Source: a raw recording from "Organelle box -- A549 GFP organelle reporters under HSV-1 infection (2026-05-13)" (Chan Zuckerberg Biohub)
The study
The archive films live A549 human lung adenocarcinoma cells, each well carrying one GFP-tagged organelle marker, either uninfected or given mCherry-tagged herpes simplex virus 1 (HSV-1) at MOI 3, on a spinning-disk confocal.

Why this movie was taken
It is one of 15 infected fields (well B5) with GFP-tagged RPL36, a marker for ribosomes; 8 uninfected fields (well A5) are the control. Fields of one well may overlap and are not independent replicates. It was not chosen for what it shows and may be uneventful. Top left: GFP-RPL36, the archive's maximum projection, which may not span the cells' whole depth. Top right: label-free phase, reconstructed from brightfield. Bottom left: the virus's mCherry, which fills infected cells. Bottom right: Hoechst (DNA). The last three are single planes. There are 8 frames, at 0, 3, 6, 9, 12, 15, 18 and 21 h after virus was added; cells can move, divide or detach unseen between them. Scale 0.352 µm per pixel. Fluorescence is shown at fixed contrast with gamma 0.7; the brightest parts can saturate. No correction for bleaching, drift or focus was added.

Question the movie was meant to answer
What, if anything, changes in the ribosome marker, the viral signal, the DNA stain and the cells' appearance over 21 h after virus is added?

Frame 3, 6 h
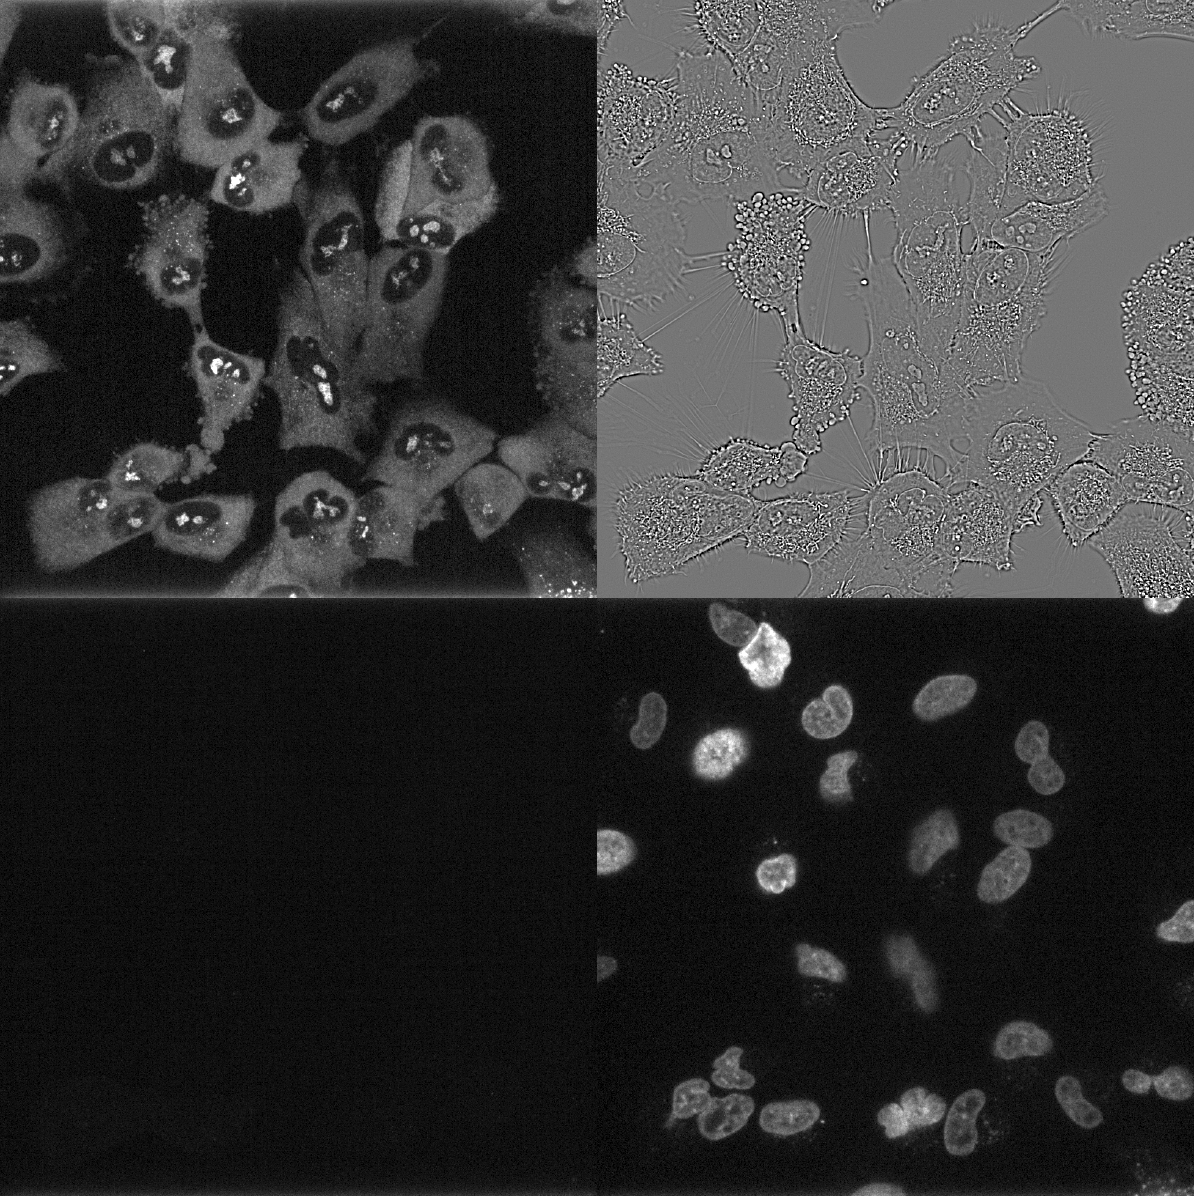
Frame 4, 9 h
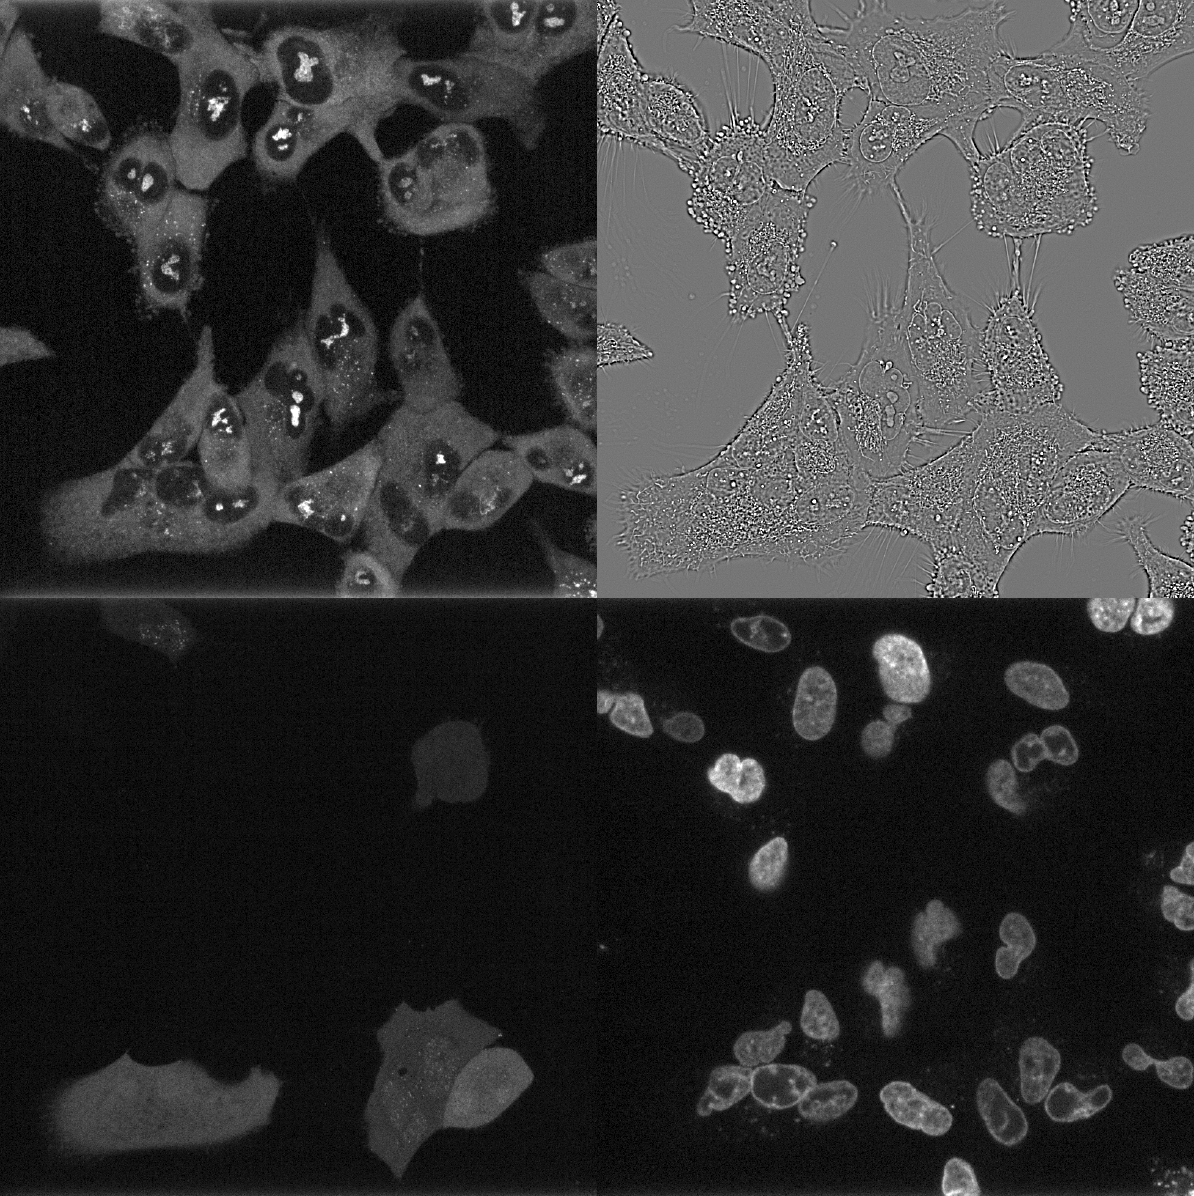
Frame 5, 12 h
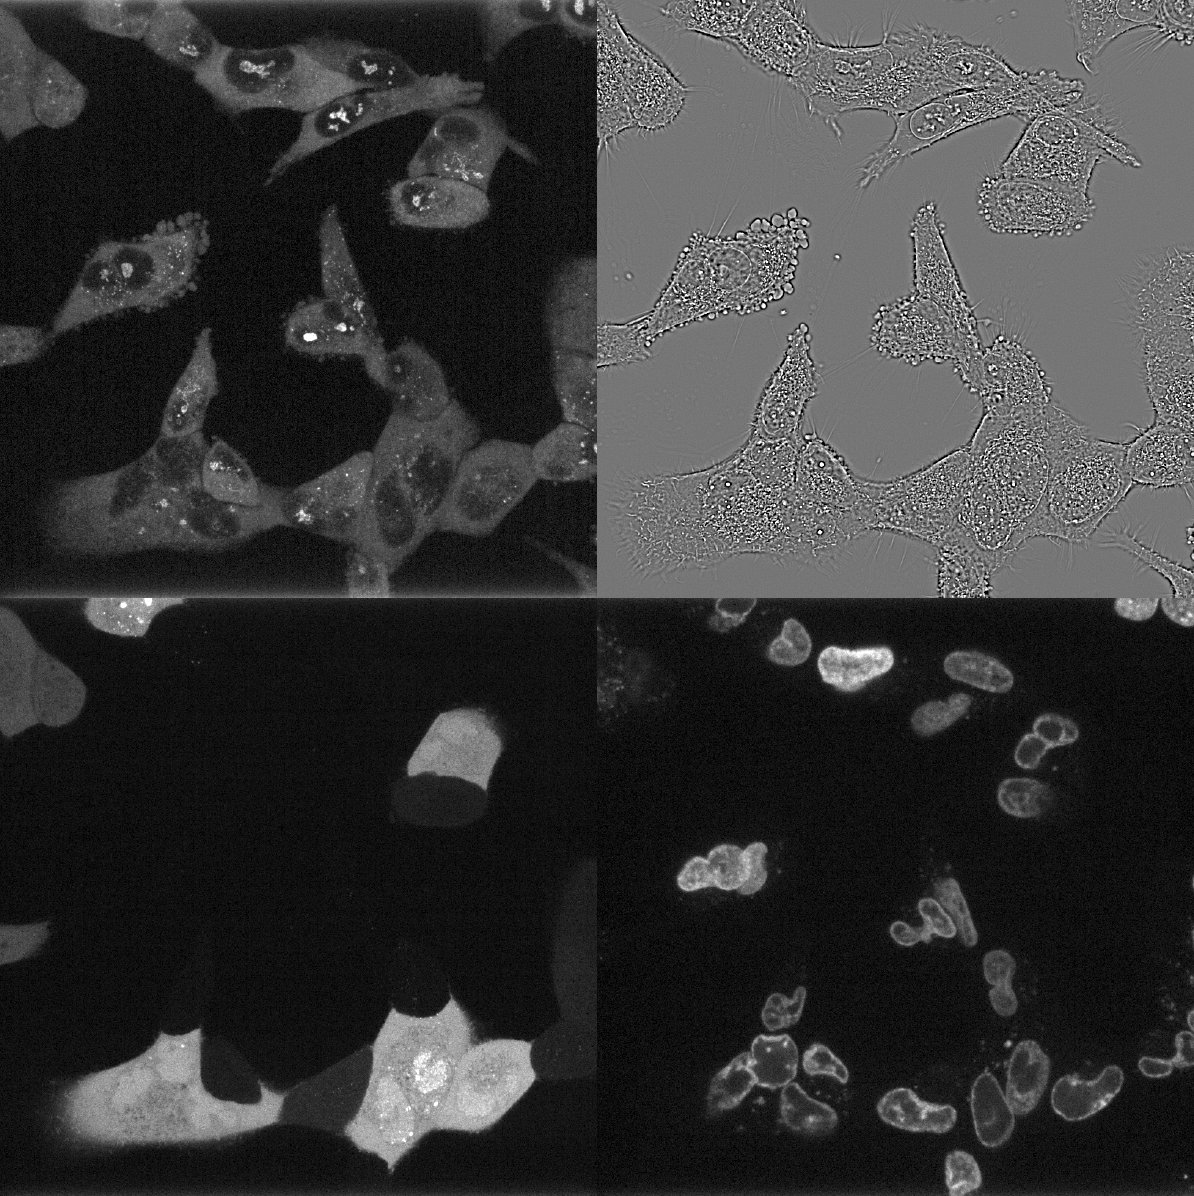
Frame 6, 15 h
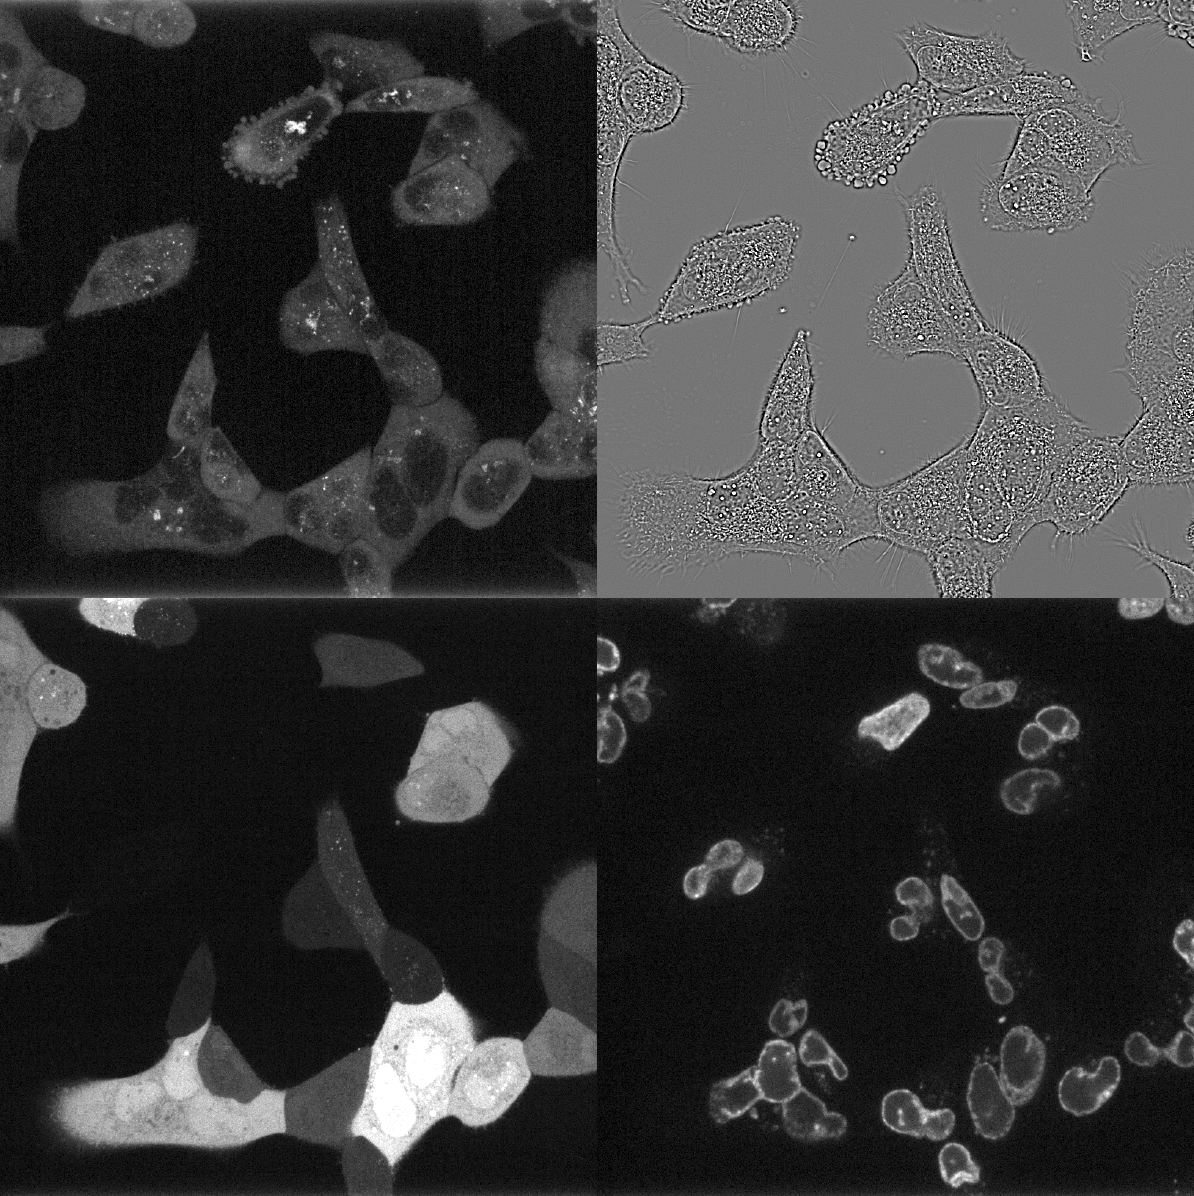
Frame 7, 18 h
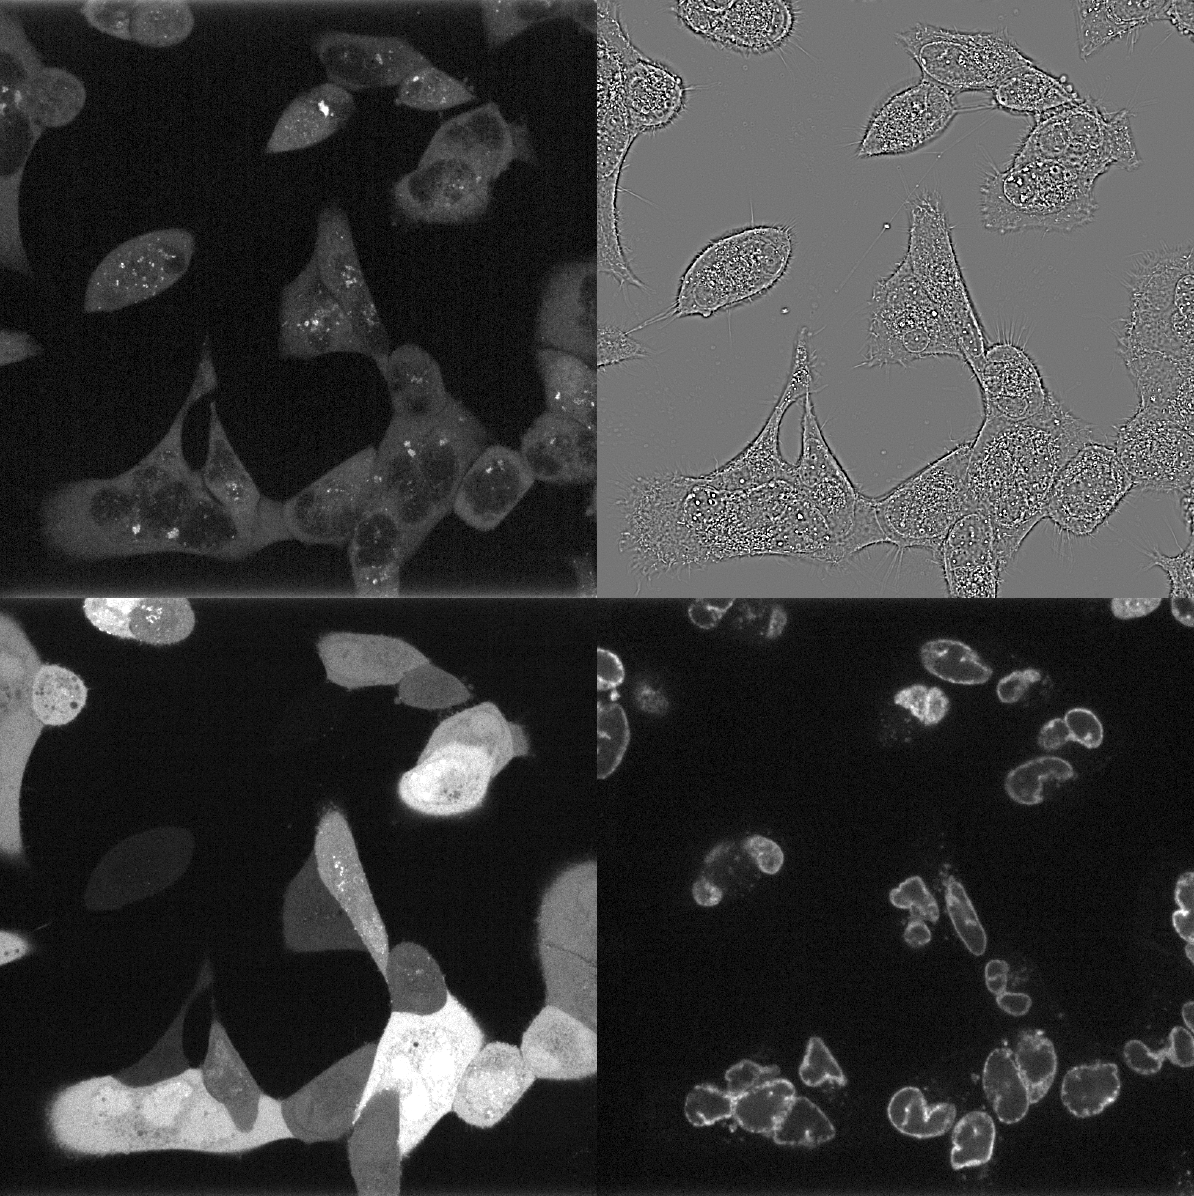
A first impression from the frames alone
Blebbing is a passing state of mCherry-dark cells that smooths as expression begins. Blebs appear at 6 h with retraction, sit mainly on cells without mCherry, and recede on the left, central, upper-right and top cells as mCherry appears or rises. RPL36 fills many blebs, and the cells go on to express virus and stay attached, so this is not terminal apoptotic blebbing. A phase of high contractility or weak membrane-cortex attachment, later calmed by viral activity, would fit; HSV-1 is known to suppress apoptosis, so a blocked death attempt is a further guess. The order repeats in several cells but the cause is not shown.

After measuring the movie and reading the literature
Herpes-infected cells bleb, then often smooth as virus shows
In one well of herpes-infected lung cells, surface bubbles were commoner on cells without visible viral signal, and in 8 of 12 hand-picked cells they were nearly gone by the time that signal was clear.

What is missing comes first. Frames are 3 h apart, there is one infected and one control well, and no mock inoculum, caspase, actin or ROCK readout is available. I did not track every cell or match dark and bright cells for shape. Cause is therefore untested.

Between 3 and 6 h after virus, the A549 sheet opens and many cells grow rounded surface blebs, some holding GFP-RPL36. Bleb density along free edges rises in the main field from 0.09 to 0.86 per 100 px at 12 h and falls to 0.07 by 21 h. The rise occurs in 4 of 4 infected fields; the full fall in only 2. Two uninfected fields never exceed 0.26.

Blebs fading while mCherry rises could reflect time alone. Within single frames, however, dark or dim edges carry more blebs than bright ones in 4 of 4 fields at 12 and 15 h, at three detector thresholds. Pooled, the 15 h values run from 2.44 on dark to 0.11 on bright edge. At 18 h this breaks down, reversing in all fields at the strictest threshold, where little dark edge is left. A false gradient at 6 h, before expression, shows that the mCherry bins carry some background error.

Of 12 cells picked by eye and followed by position, 8 have 4-12 blobs at background-level mCherry and 0-1 once signal is clear. In 3 of the 8 most of the fall came before clear signal. Three cells do not follow: one keeps blebs for 9 h while dim, one has visible blebs while bright, and one is scored poorly by the detector. A fourth never lit up. The earliest expressers show little blebbing at 6 h.

The 8 cells stay attached and gain viral signal, so terminal apoptosis is unlikely for them. Several nuclei are lobed or in separate bodies, so a blocked death attempt remains open; HSV-1 is known to induce and later block apoptosis.

Phase and mCherry are single planes, and a change in cell height could hide blebs or dim signal. The GFP projection also shows blebs and later smooth outlines by eye, so this is unlikely to explain all of it. Gamma and the black point limit detection of faint mCherry.

The best reading, about 55%, is an early cytopathic phase in cells already infected. Respreading and fusion are a serious rival. US3-type actin remodelling, shown chiefly in pseudorabies, is only a candidate.

The nearest opened paper images HSV-1 live without label and reports late surface roughening, with early blebbing scored for vaccinia. Left as new is the order of blebs and reporter in single HSV-1-infected A549 cells: a new case of a known kind.

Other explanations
1. Shape or contact: retracted cells bleb and then smooth when they respread or join syncytia, and bright cells happen to be spread or fused. For: D, G and fused cells. Against: A and B smooth while compact. Not tested by shape matching. About 25%.
2. Clock, inoculum or medium effect independent of each cell's infection: for, only one infected and one control well, no mock inoculum documented; against, the same-frame gradient at 12-15 h and dark L still blebbed at 21 h. About 8%.
3. Apoptosis, terminal or blocked: for, several inspected blebbed cells have lobed or multiple Hoechst bodies (A: lobes at 12 h, two separate bodies at 18 h; the B5_14 cell also several), so fragmentation is not excluded. Against terminal death: the 8 tracked cells stay attached and gain mCherry. Terminal about 4%; a blocked attempt is a variant of the main reading, not separable.
4. Artefact (focus, single plane, detector): about 8%. Phase and mCherry are single planes, so height change could hide blebs; against it, the GFP maximum projection also shows blebs on A and B and later smooth outlines by eye.

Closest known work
Nearest opened: PMC6249643, label-free live HSV-1-GFP in HeLa, CPE from 8-10 h, surface roughening at 16 h; blebbing scored over time for vaccinia, with more blebbing at 2-8 h under AraC. Left as new: the order of blebs and reporter within single HSV-1-infected A549 cells.
PMC5425256 (opened at passages): vaccinia F11, RhoC-ROCK contraction and blebbing; says these are frequent viral CPE. Different virus, mechanism tested.
PMC6518028 (opened at passages): HSV-1 induces and later blocks apoptosis; blebbing used as an apoptosis sign with CHX or ICP0 transfection, not transient blebs in productive infection.
PMC3185536 (opened at passages): review of HSV apoptosis balance.
PMC5850386 (opened at passages): review; pseudorabies US3 breaks down stress fibres and phosphorylates RhoA, transfer to HSV-1 untested; KSHV TK-RhoA-ROCK contraction said not conserved in HSV-1.
PMC8310316 (opened at passages): live HSV plaques; no bleb timing in passages read.
PMC13431605 (abstract only): HSV-1 US3 drives F-actin remodelling.

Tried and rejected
A first LoG detector marked filopodia and nuclear edges and was replaced by an isotropic-blob test. At the loose threshold 8 controls rise to 0.51-1.31, so it is unspecific. The 18 h comparison was dropped as support because it reverses in 1 of 4 fields at threshold 14 and 4 of 4 at threshold 20. My earlier statement that blebbed nuclei were unfragmented is withdrawn: several Hoechst bodies are separate or lobed. Bleb onset was not timed in single cells; only the field-level start (3 to 6 h) was.

